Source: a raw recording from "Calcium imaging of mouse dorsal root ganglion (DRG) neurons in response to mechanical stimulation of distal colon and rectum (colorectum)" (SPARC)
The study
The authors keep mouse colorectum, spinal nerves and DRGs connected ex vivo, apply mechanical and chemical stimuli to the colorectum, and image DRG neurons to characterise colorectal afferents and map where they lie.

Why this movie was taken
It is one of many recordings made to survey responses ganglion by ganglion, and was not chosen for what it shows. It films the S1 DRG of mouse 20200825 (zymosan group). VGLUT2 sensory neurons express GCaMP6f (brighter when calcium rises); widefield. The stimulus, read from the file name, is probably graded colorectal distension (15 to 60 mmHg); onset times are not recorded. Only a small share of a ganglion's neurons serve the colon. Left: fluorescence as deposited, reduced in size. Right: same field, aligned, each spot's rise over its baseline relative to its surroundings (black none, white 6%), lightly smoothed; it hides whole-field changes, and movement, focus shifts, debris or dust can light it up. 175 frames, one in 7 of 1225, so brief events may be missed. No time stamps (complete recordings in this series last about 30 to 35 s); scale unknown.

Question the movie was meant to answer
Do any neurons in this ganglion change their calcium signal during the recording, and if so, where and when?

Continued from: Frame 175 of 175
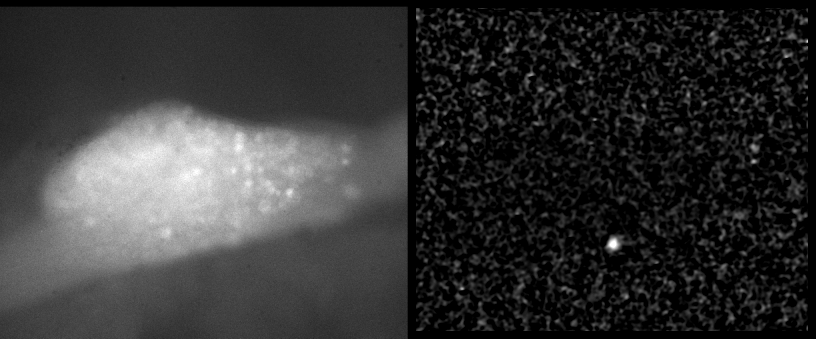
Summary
DRG somata report spikes indirectly: spikes arriving along the axon open voltage-gated calcium channels, GCaMP6f brightens, and the signal fades as calcium is cleared. Times assume about 0.2 s per sampled frame. Most of the ganglion stays near baseline. A taper neuron probably fires briefly at frames 8 to 12 (about 2 s). In the broad body, one neuron flickers near frame 44 and fires at frames 50 to 57 (10 to 11 s); a separate mid-body neuron fires near frame 74 (15 s) and again near frame 139 (28 s), with fainter flickers between; a third, toward the blunt end, rises weakly at frames 84 to 95. The clearest responder, on the lower margin, flickers weakly near frames 52 and 65, bursts strongly from frame 93 (peak 101, about 20 s), again at frames 108 to 114 and 121 to 129, and from frame 163 until it is still climbing at frame 175. An inner body soma is raised from frame 108 to about 136. The marginal pair raised at the start fades, probably partly through misalignment. The ganglion jolts near frames 9, 40 and 106 and moves back near 66 to 70 and 131 to 141; the largest jolt lights up the lower margin and two trunk somata.

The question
Yes for activity, only partly for its cause. At least one neuron very probably changes its calcium signal: the soma on the lower margin, where the body narrows into the taper. Its first strong burst comes without the margin band, its last while the ganglion is still, and a second recording of the ganglion shows the band without these bursts despite a larger shift. The taper response (frame 9), the body responses (frames 54, 74, 90 and 139) and the inner soma (frames 108 to 136) are probable but weaker. The early marginal pair, margin band, trunk somata, the spot beside the lower-margin neuron and specks do not count. No stimulus onsets are recorded. The jolts at frames 9, 40 and 106 recur almost exactly in the second recording and match the starts of three of four movement blocks, each about 24 frames, in another S1 ganglion under known graded distension. Earlier work in this kind of preparation used four computer-controlled steps of 5 s (PMC6513768), so steps near frames 8 to 32, 40 to 64, 72 to 97 and 106 to 130 are likely but inferred. The taper neuron would then fire at the first onset and the inner soma through the last step.

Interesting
First, the lower-margin neuron does not simply follow the inferred steps. Its first strong burst starts late in the third and peaks after it, two more fall within the fourth, and it resumes several seconds after the last. This could mean gut contractions, after-discharge or spontaneous, perhaps sensitised, firing. I am very confident that it is active, not why. Synchronised pressure records, repeated trials and unstimulated recordings in zymosan and control mice would separate these.

Second, the inner body soma rises with the largest jolt, drops to a plateau with small ups and downs, and fades as the ganglion moves back. It behaves like an adapting, high-threshold afferent; in earlier work 45.5% of S1 colorectal afferents were high-threshold muscular ones (PMC6513768). Confidence is moderate to low, because a focus change shares that timing, although the soma stays nearly flat in the second recording, possibly at another depth, where the jolt is twice as large. Its early rise alongside the lower-margin neuron could also reflect coupling, since colonic inflammation increases satellite glial coupling in mouse DRG (PMC4602093), but their later time courses differ. Repeated steps at one focus, with colon retrograde tracing and a gap-junction blocker, would test this.

Third, the jolts repeat on schedule, so they are probably driven by the stimulus pulling through the nerves. I am confident of movement and fairly confident of its link to the protocol. Tracking gut wall, pressure and ganglion together, with a calcium-insensitive reference fluorophore, would separate motion from firing.

